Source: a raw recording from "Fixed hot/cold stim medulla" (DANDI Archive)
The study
The authors image live larval zebrafish by two-photon microscopy while the water flowing past them is warmed and cooled, to ask how neurons of the medulla (hindbrain) represent hot and cold.

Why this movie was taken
It is one of many recordings; optical planes were imaged one after another, each during its own run of the same temperature sequence. This is plane index 16 of fish 92 (5 days post fertilisation, nac -/-; Elavl3-H2B:GCaMP6s), aimed at the medulla; neighbouring regions may be included. The indicator sits in neuronal nuclei, which brighten when the neuron is active. One grey panel, 0.893 µm per pixel (about 400 µm across), 171 frames, 0-1068 s. Approximate temperatures: 24.5 °C at start; cooling to 18.8 (28-78 s); back to 24.5 (by 107 s); warming in steps to 32.3 (140-224 s); near 31.4 until 309 s; cooling to 18.1 (by 412 s), held to 497 s; 24.5 (by 545 s), held to 624 s; 31.1 (by 665 s), held to 727 s; cooling to 25.4 (by 806 s) and 18.2 (by 924 s); 27.3 (by 1008 s); 24.6 (by 1053 s); 27.6 at end. Each frame averages 15 raw frames (6.3 s), so fast events are blurred; smoothed, fixed contrast, no motion or bleaching correction; speckle is photon noise and focus may drift. Orientation may be rotated or mirrored. Not chosen for content; may be uneventful.

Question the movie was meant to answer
Does nuclear calcium signal in this plane change with water temperature, and if so, where and when?

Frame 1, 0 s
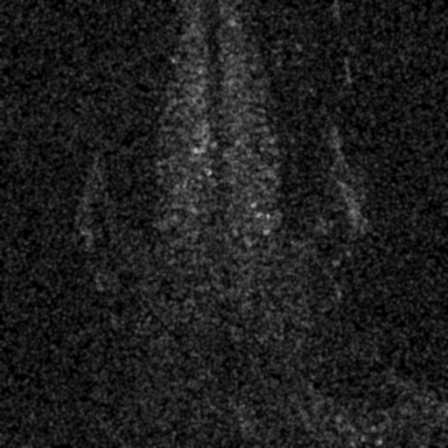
This plane probably cuts through the larval hindbrain: two columns of packed neuronal nuclei flank a dark midline, narrow toward one end and broaden toward the other. The narrow end is probably the caudal medulla leading to the spinal cord, although the orientation is not given. H2B tethers GCaMP6s to chromatin, so each nucleus reports the calcium that reaches it after its neuron fires. That signal rises and decays over seconds, and it follows sustained activity better than single spikes. The faint, roughly paired streaks on either side lie outside the columns and could be cranial ganglia, tissue borders or skin; the frame cannot separate these.

In zebrafish, warmth and cold are known to be detected by sensory neurons of the trigeminal and dorsal root ganglia, whose input reaches the hindbrain, where it can influence swimming. The changing water temperature will test whether medullary neurons follow absolute temperature, its rate of change, or neither.

At 24.5 °C, before any stimulus, most nuclei are dim, as expected for low activity. A few stand out, beside the midline in one column and in a small cluster at the broad end of the other. They may be tonically active or simply express more indicator; only later changes can tell.

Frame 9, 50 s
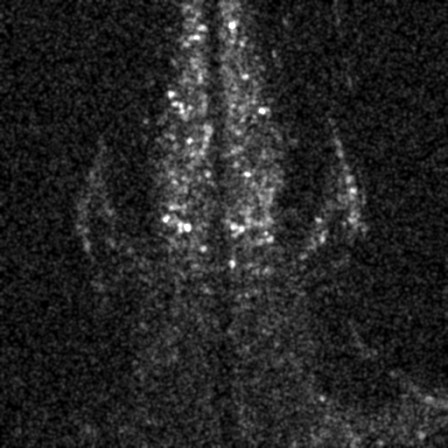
Within about six seconds, partway through the first cooling, neurons across both hindbrain columns become active together. Up to 44 s only small clusters at the broad end brighten gradually, on both sides, and this begins by 25 s, before cooling starts, so it cannot simply be a cold response. By 50 s many scattered nuclei shine from the narrow end to the broad end, with the brightest roughly paired across the midline. The neurons in between brighten less, so recruitment is selective.

Cold input passing a threshold could drive this, but so abrupt and bilateral a burst also fits a swim or struggle, in which premotor and reticulospinal neurons fire together; tail movement is not recorded here. The lateral streaks also change shape and show new bright points, so a shift in focus may have brought different nuclei into view and exaggerated the jump. A response that returns with later coolings would favour temperature.

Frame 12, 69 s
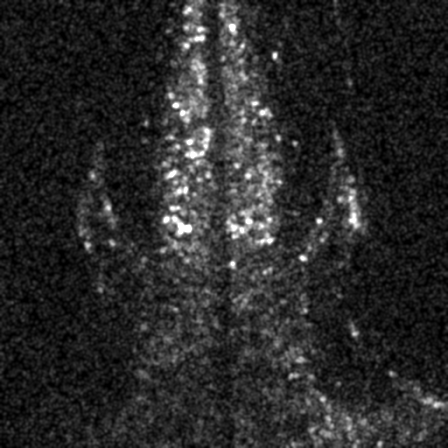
As the water nears the cold end of its first ramp, more hindbrain neurons join and the activity is sustained. Nuclei at the broad end form dense bright clusters on both sides of the midline, and new ones light up along the middle of both columns. In one column, an arc of nuclei beside the midline brightens steadily, with no clear counterpart across it.

The rise is not smooth. At 57 s many nuclei and parts of the lateral streaks fade or shift together, then largely reappear in place by 63 s. Nuclear GCaMP6s decays too slowly for so brief a loss to be easily read as silence, so the fish probably moved and carried the plane out of focus.

After this recovery, recruitment still grows to 69 s. That fits increasing cold drive better than one brief swim, although repeated struggling, arousal or a small lasting focus change could contribute. Whether these nuclei dim on rewarming is the next test.

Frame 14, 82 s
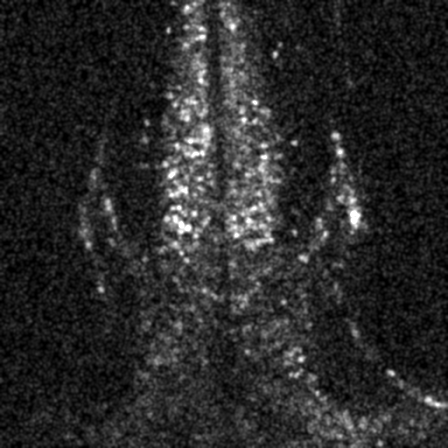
Hindbrain recruitment reaches its highest level so far as the water approaches its coldest point. By 75 s, nuclei brighten along both columns, including the narrow, probably caudal end, while the paired clusters at the broad end and the one-sided arc stay bright. This continued growth fits neurons that follow how cold the water is, or that integrate cold input over tens of seconds, though growing arousal or repeated struggling would look similar.

By 82 s, just as rewarming begins, many of the brightest nuclei have dimmed or disappeared, including a single bright nucleus near the midline just beyond the broad end. Neurons released from cold drive could fade this way, but the arc blurs, and new points and fine streaks appear in and around the lateral tissue. The fish therefore probably moved again, shifting the plane as at 57 s. If the nuclei reappear in place, the drop was mainly movement; if they keep fading during rewarming, a cold response becomes more likely.

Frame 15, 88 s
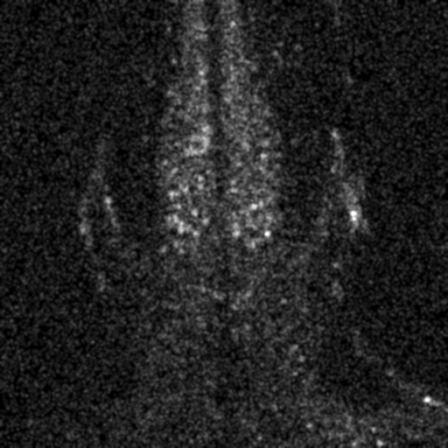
As rewarming begins, neurons across both hindbrain columns lose much of their nuclear calcium signal. The loss is uneven: bright nuclei at the narrow end and along the middle almost all sink into a diffuse glow, while the broad-end clusters persist at reduced brightness and one nucleus near the edge of its column stays bright. The one-sided arc keeps its position but fades.

This is what neurons released from cold drive should do, and the water is still cooler than baseline, so some may be responding to the end of cooling rather than to absolute temperature. Fading after a bout of struggling would look similar. However, the lateral streaks and the isolated points outside the columns dim too, and the drop is steep for nuclear GCaMP6s over about six seconds. A shift in depth, with little sideways movement, therefore probably adds to the loss. The nuclei have not reappeared as they did at 63 s, which modestly favours a real decline; the next frames must show whether it lasts.

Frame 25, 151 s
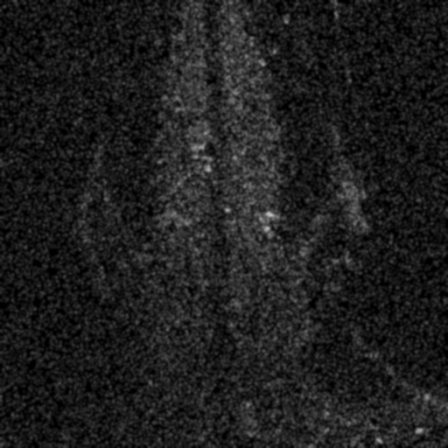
The broad recruitment seen during cooling has largely subsided and stays low after the water returns to 24.5 °C. By 101 s most nuclei in both columns have sunk into a faint glow, and they do not regain their cold-period brightness. This strengthens the case for a real decline at 88 s. It fits loss of cold drive, although recovery from struggling or a lasting change in depth could contribute.

A sparse set remains: a short chain of nuclei at the outer edge of one column's broad end, and a few beside the midline in the other. They occupy much the same places as the nuclei that stood out at 0 s, so they are probably tonically active or strongly expressing cells. Their flicker is not clearly thermal: the chain blurs at 119 s as an oblique streak crosses it, suggesting movement, then resolves again by 132 s.

Warming has only just begun, and by 151 s no widespread warm response is visible; both columns are slightly dimmer and softer than at 138 s.

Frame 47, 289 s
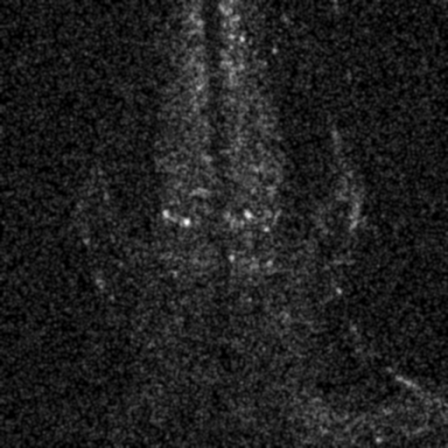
Hindbrain neurons stay mostly quiet through the early warming steps, fire one brief burst on the way to the peak, and then a sparse bilateral set becomes steadily active. At 176 and 195 s both columns give only a diffuse glow. At 214 s, near 30-31 °C, scattered nuclei midway along both columns and at the broad end flash together, and most have gone by 220 s. So short a burst fits a swim or struggle better than steady warm drive. The tissue is then displaced about 3 µm toward the narrow end, so some of these nuclei may have slid into view.

From about 232 s, with the water held warm, nuclei shine in a transverse row at the broad end of both columns, and the tissue flanking the midline brightens toward the narrow end. Much of the row persists to 289 s, so this is sustained activity in a small group, unlike the broad recruitment during cooling. High-threshold or slowly integrating warm drive could explain the delay; arousal, or a change in depth accompanying the displacement, could too. One mid-column nucleus that flares at 264 s looks like a transient unrelated to the steady temperature.

The outer-edge nuclei I called probably tonic fade as the water warms, by about 163-176 s, which weakens that reading unless warmth suppresses them. Dimming of the row during the coming cooling would support warm drive.

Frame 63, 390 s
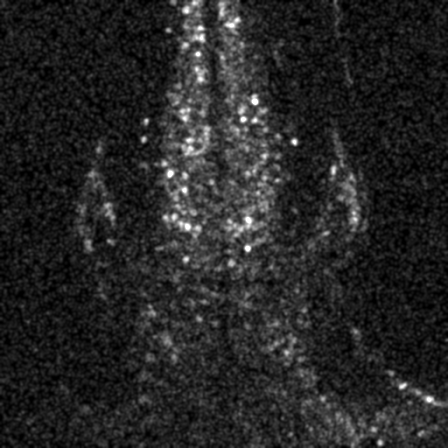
The second cooling again recruits hindbrain neurons on both sides, which strengthens the case for cold drive. Recruitment starts at the narrow end: a few nuclei flanking the midline there are already bright early in the ramp and grow from about 327 to 346 s, while the middle of both columns is still quiet. By 358 s a compact cluster midway along one column lights up, and it persists at 371 s. If the ramp is roughly even, the narrow-end cells brighten at 26-29 °C and the mid-column cluster near 25 °C, at or above baseline. These early cells may therefore follow falling temperature, or cold relative to recent warmth, rather than absolute cold.

Between 371 and 390 s recruitment becomes widespread, most steeply at the end, at roughly 21-22 °C, close to the temperature of the first burst. An arc beside the midline in one column, faint at 371 s, brightens, probably the one seen in the first cooling. Struggling could add to this jump, and because the lateral tissue and isolated points outside the columns also brighten, so could a focus shift.

The transverse row outlasts the warm period and is still bright at 390 s, which weakens my warm-drive reading; tonic activity or high expression now fits better.

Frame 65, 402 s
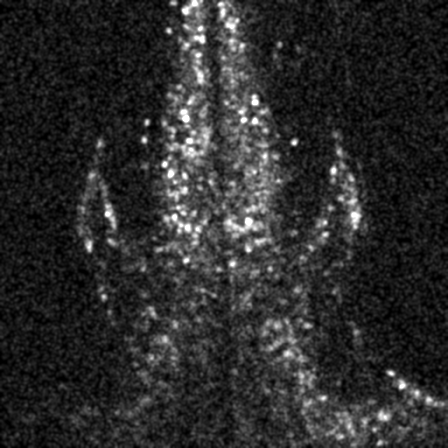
Hindbrain neurons stay recruited and more join as the water nears its coldest, after a brief interruption that is probably movement. At 396 s nuclei fade along both columns, most at the narrow end, and isolated points outside the columns dim with them. By 402 s many return in the same places, including a four-nucleus group midway along one column and the isolated point beside it. Such a fast, reversible loss repeats the dip at 57 s and does not suggest silencing.

Beyond this recovery, more nuclei shine than at 390 s at the narrow end of both columns and along the outer part of one, as growing or accumulating cold drive would produce. Lateral tissue and tissue beyond the broad end also brighten, while a fine lateral streak vanishes, so the plane has probably not returned to exactly the same depth, and some gain may be optical.

The fish may have moved briefly in both coolings, so some activity here could be motor. Sustained struggling is less likely: free-swimming larvae given five minutes in water cooled to about 18 °C afterwards swam more slowly and froze more (PMC5025543).

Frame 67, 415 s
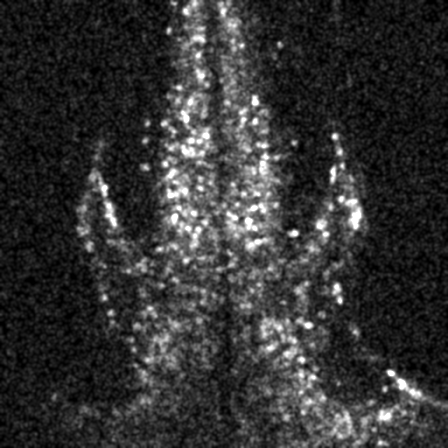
Hindbrain neurons stay recruited as the water reaches about 18 °C, and the balance of signal moves toward the broad end. Several nuclei hold their places and brightness throughout, including those in the group midway along one column and the brightest one at the broad end of the other. Around them more nuclei brighten stepwise at 408 and 415 s, most clearly in the broad half of the second column. These stable cells make continued cold-period activity likely, as neurons driven by absolute cold or integrating it would show, although arousal or struggling remains possible.

The gain is probably part optical. Over the same 13 s, nuclei at the narrow end soften into a diffuse glow, while tissue beyond the broad end brightens and its midline sharpens. Beside one column, an isolated point dims as another emerges. A slow tilt or depth drift fits this opposite change better than cold silencing one end while exciting the other. Persistence of the stable nuclei during the cold hold will be the cleaner test.

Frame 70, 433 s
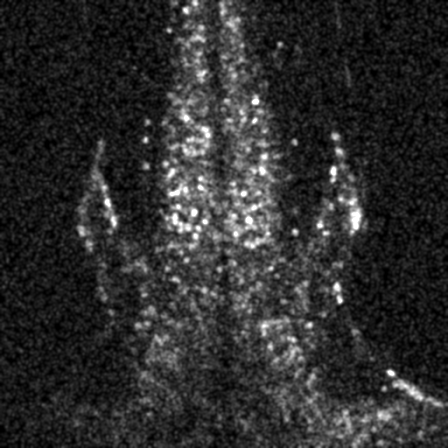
Once the water settles near 18 °C, hindbrain activity narrows: a set of neurons at the broad end of both columns stays active while many others fade. The same nuclei there remain bright from 415 to 433 s, including the brightest one in the second column. Nuclear GCaMP6s decays within seconds, so this early persistence fits continued firing in cells that follow absolute cold, though tonic activity or high expression could keep some of them bright.

Recruitment in the broad half of the second column peaks around 421 s. By 433 s nuclei there, at the narrow end and in the group midway along the first column have softened. Neurons sensitive to falling temperature, or adapting to cold, would decline this way, as would a fish recovering from a struggle.

Part of the decline is probably optical: tissue beyond the broad end and an isolated point beside the column dim too, while fine lateral streaks emerge. The rest of the cold hold should show whether the persistent set adapts.

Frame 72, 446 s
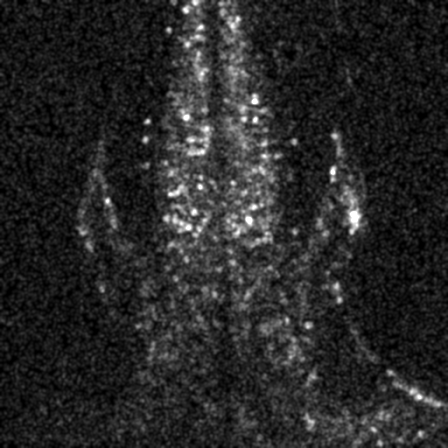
Hindbrain activity keeps narrowing during the cold hold, though the temperature is now steady. In the broad end of both columns many nuclei fade gradually through 440 s, leaving a smaller set: the brightest nucleus in the second column barely changes, and a cluster in the first stays bright but softer. Steady firing to absolute cold could hold these up, and adaptation or loss of the falling-temperature signal could dim their neighbours. Tonic activity or high expression would also explain the brightest nucleus.

The decline is not uniform. Some nuclei at the narrow end become more distinct, as do a few at the outer side of the second column, while tissue beyond the broad end dims. This partly reverses the imbalance at 415 s, so it fits the plane tilting or drifting back better than cold exciting one end and silencing the other. Lateral tissue in the first column's flank dims too, so part of the apparent adaptation is probably optical. The few stable nuclei remain the more trustworthy cold-response candidates, to be tested by rewarming.

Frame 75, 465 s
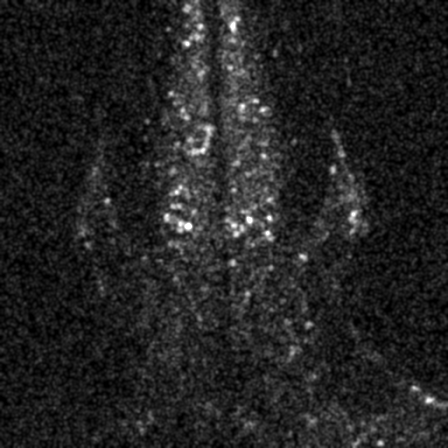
Most hindbrain neurons lose signal over this part of the cold hold, while a small set stays bright at a steady temperature of about 18 °C. Nuclei between the narrow and broad ends sink into a diffuse glow, but clusters at the broad end of both columns persist, and the brightest nucleus in the second column keeps its place. Sustained firing to absolute cold could hold these cells up while others adapt, although high expression or tonic activity remains possible.

In the first column, the nuclei beside the midline become clearer by 452 s and now form an open loop about 20 µm across, too large to be one nucleus. Its one-sidedness could reflect local activity or a tilted plane.

Depth is probably changing too: lateral tissue, isolated flanking points and tissue beyond the broad end dim, different nuclei appear midway along the second column, and a new point emerges outside its broad end. The overall decline therefore cannot be read as adaptation alone.

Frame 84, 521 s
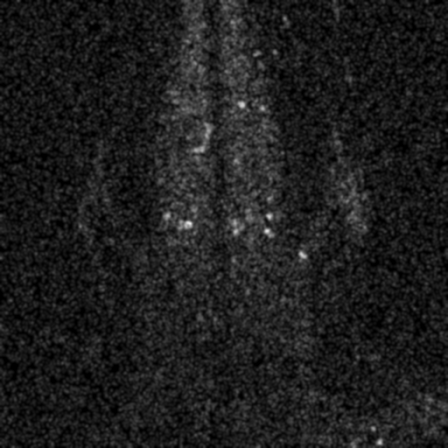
Hindbrain neurons stay active to the end of the cold hold, then most lose signal during rewarming, repeating the decline seen after the first cooling. Clusters at the broad end remain bright through 490 s, and several nuclei at the narrow end stay clear, so activity survives over 70 s of steady cold. By 503 s, just after rewarming begins, the narrow end softens. By 521 s, with the water probably near 21 °C, both columns are mostly diffuse and only dim remnants of the clusters persist.

The brightest nucleus in the second column fades between 490 and 503 s while close neighbours stay bright, which weakens the high-expression reading and fits loss of cold drive. Fading while the water is still cool also suits release from cold or sensitivity to the direction of change.

Lateral tissue, the isolated flanking point and a distant streak dim too, so a depth change probably contributes. The loop reopens into an arc by 477 s, during steady cold, so its outer side was not a lasting cold response.

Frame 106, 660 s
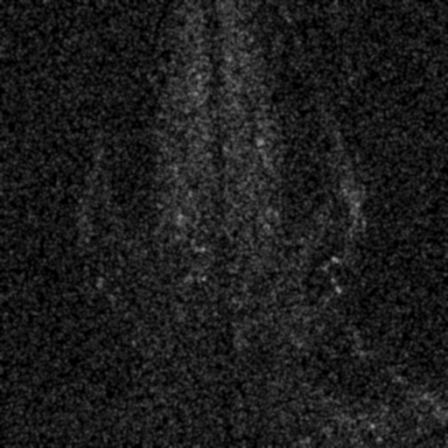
Most hindbrain neurons stay quiet after the return to 24.5 °C and through the second warming, apart from one brief burst at steady temperature. By 547 s, as the water reaches baseline, the broad-end cluster in the column with the arc is nearly gone and the rest of both columns is diffuse. This low state lasts through most of the 24.5 °C hold, which strengthens the link between broad recruitment and cooling. At 609 s, before warming starts, both columns brighten weakly together for about six seconds, most along the outer edge opposite the arc. With no temperature change to drive it, this is probably spontaneous, swim-related or a focus jump, and it is far weaker than the cold response.

A pair of nuclei at the outer edge of the column opposite the arc remains active through 635 s, at baseline and into early warming, so neither needs cold. By 660 s, near 30 °C, both have sunk into the glow. Probably the same outer-edge group faded during the first warming; tonic cells suppressed by warmth now seem plausible, reviving part of the tonic reading I had weakened.

Depth is the rival explanation: between 635 and 660 s the tissue slides about 2-3 µm toward the narrow end, the arc, faintly visible at 616 s, disappears, and new points emerge beyond and beside the broad end. Those points therefore cannot yet be called warm responses, and no widespread warm recruitment appears.

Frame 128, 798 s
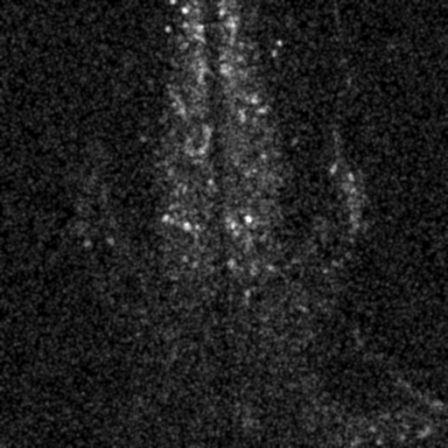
Hindbrain neurons respond in two stages, a small set late in the warm hold and a broader population during cooling. Both columns stay diffuse through 704 s, near 31 °C. By 729 s, as the hold ends, a bilateral transverse row emerges at the broad end, brightens by 754 s and persists. It appeared similarly late in the first warm period, so slow warm integration regains weight over the tonic reading I preferred at 390 s. Its growth during cooling instead suits release from warmth or sensitivity to falling temperature.

Narrow-end nuclei brighten by 773 s. By 798 s, small mid-column groups, flanking points and the one-sided arc have joined. If the ramp is even, the water is still about 26 °C, above baseline, so these cells probably sense cooling, or cold relative to recent warmth, rather than absolute cold alone.

Lateral points fade as the row strengthens, so depth is shifting too. Depth drift locked to temperature could recur each cycle, so repetition alone does not exclude it.

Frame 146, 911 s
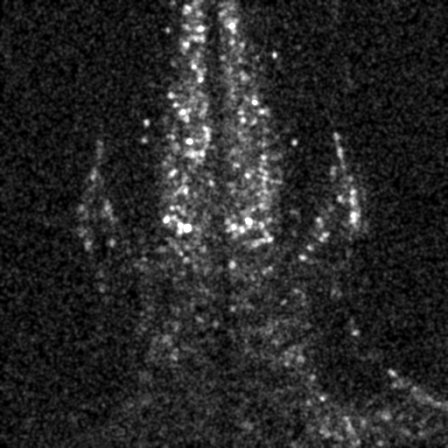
Hindbrain neurons fall quiet when this cooling nearly stops, then fire broadly again near its cold end. After 806 s the water only drifts from 25.4 to 24.2 °C over a minute. Many nuclei recruited by 798 s dim but hold their places at 817 s, then drop abruptly at 823 s, while the dim loop beside the midline stays in place, so the plane was not wholly lost. Cells sensitive to falling temperature would stop here; adaptation, the end of a struggle or a small depth shift could also do it.

Broad-end clusters return weakly from 854 s and clearly by 873 s, as steeper cooling begins, and the arc sharpens by 892 s. At 898 s, near 21 °C if the ramp is even, scattered nuclei light up along both columns, and by 911 s, near 19.5 °C, recruitment runs end to end. The two earlier broad jumps also came at about 21-22 °C. Three onsets in one narrow range support an absolute cold threshold for most of this population, alongside the smaller group that answered cooling above baseline. The transverse row's sites, bright late in both warm periods, now fire strongly in cold, so I should not treat that row as warm-specific.

Lateral streaks and tissue beyond the broad end sharpen too, so refocusing or movement probably exaggerates the jump.

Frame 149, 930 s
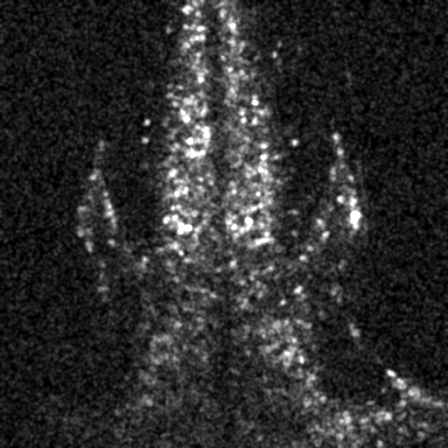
Hindbrain neurons reach their broadest recruitment of this cooling as the water settles near 18 °C, and more join in the broad half of both columns. Nuclei there become denser stepwise at 917 and 924 s and again at 930 s, while the brightest broad-end clusters and the transverse row hold their places. The arc beside the midline fills in to a loop, as it did in the second cold period, so its cells probably respond to cold repeatedly. Growth to the minimum fits absolute cold or accumulating cold drive, though arousal remains possible.

At 930 s the water has only just stopped cooling, and no decline has begun. Slow nuclear calcium makes the reporter lag its neurons, so a brief continued rise cannot separate cells that follow cold from cells that follow the fall itself; the hold that starts now can.

Some narrow-end nuclei soften while tissue beyond the broad end brightens and new points emerge there. The columns also sit about 2 µm farther toward the broad end than at baseline, as they did in both earlier cold periods, so a temperature-locked displacement, probably with some change in depth, is a serious rival for the regional gain.

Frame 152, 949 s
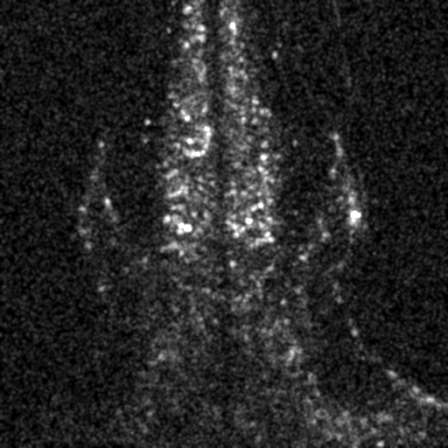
Hindbrain neurons begin losing their broad activity while the water is still held near 18 °C, so this decline is not a response to rewarming. From 930 to 949 s many nuclei midway along both columns fade stepwise and the area of bright nuclei falls by about 40%, while the brightest broad-end clusters and parts of the transverse row hold their places. A few narrow-end nuclei also stay clear. The second cold hold showed the same narrowing, so adaptation to steady cold, or loss of a falling-temperature signal, is the simplest reading; the cells that persist are better candidates for absolute cold. Recovery from a struggle would look similar.

Depth probably contributes: tissue beyond the broad end, two distinct nuclei there and most flanking points dim too, while a fine lateral streak emerges. These outlying points could also be neurons adapting in parallel.

The midline arc stays sharp and one bright nucleus remains beside it, within the open side of the curve. The arc is a continuous curved band rather than a row of separate round nuclei, so it may be several cells packed along a boundary, cut obliquely.

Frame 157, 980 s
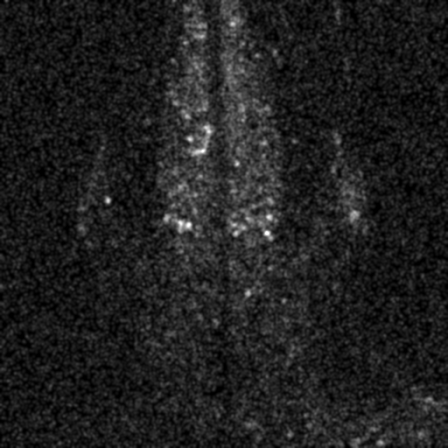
Hindbrain neurons keep adapting through the cold hold, then lose most of their remaining activity almost as soon as rewarming begins. At 955 and 961 s nuclei toward the narrow end and midway along both columns become clearer again at a steady 18 °C. Flanking points brighten at 955 s too, so renewed struggling or refocusing probably interrupts the slow decline rather than new cold drive.

Nuclei then dim through 974 s, when the water has only begun to warm, and sink abruptly into a diffuse glow by 980 s, near 19 °C. That is still deep cold, so absolute temperature alone cannot explain the last step. Neurons inhibited by warming, or driven by falling or steady cold and released as it reverses, would drop this early. However, flanking points, lateral tissue and the distant streak fade in the same six seconds, so the step probably includes a depth change.

The broad-end clusters persist, dimmer, and the midline arc stays distinct. Their slower loss could reflect firing that tracks absolute cold, high expression or slow calcium decay.

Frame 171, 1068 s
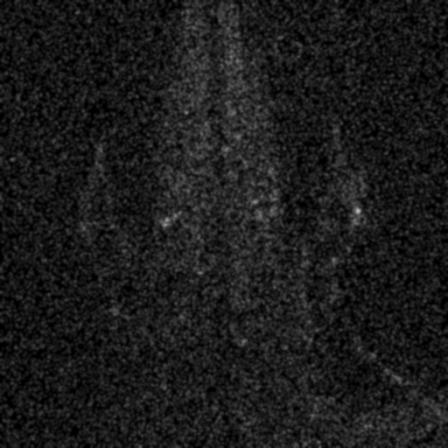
Hindbrain neurons complete their third return to quiet before the water is back at baseline. By 993 s, near 23 °C, the midline arc and the first column's broad-end cluster have nearly vanished, and both columns are as dim as at rest. The two earlier recoveries were also complete by about 21-22 °C, close to the temperatures at which broad recruitment had started. A chain at the outer edge of the second column stays bright longer, and by 1011 s, near 27 °C, it too has sunk into the glow. This fits loss of cold drive, with the chain probably less cold-dependent; a couple of dim nuclei near its site at 1037 s are too weak to confirm suppression by warmth.

The small cooling from 27.3 to 24.6 °C recruits no broad population, although its average rate resembles the cooling that brightened a smaller group by 798 s. Falling temperature alone therefore seems insufficient; depth of cooling or recent warmth probably matters too. While the water was warmest the columns lay 3-4 µm toward the narrow end, so some cells may also have left the plane.

By 1068 s a few broad-end nuclei reappear, but a distant fine streak emerges with them, so refocusing is likely. Overall, broad recruitment accompanied all three large coolings, most consistently at the broad end; movement and depth remain partly unresolved, and no comparable warm response appeared.

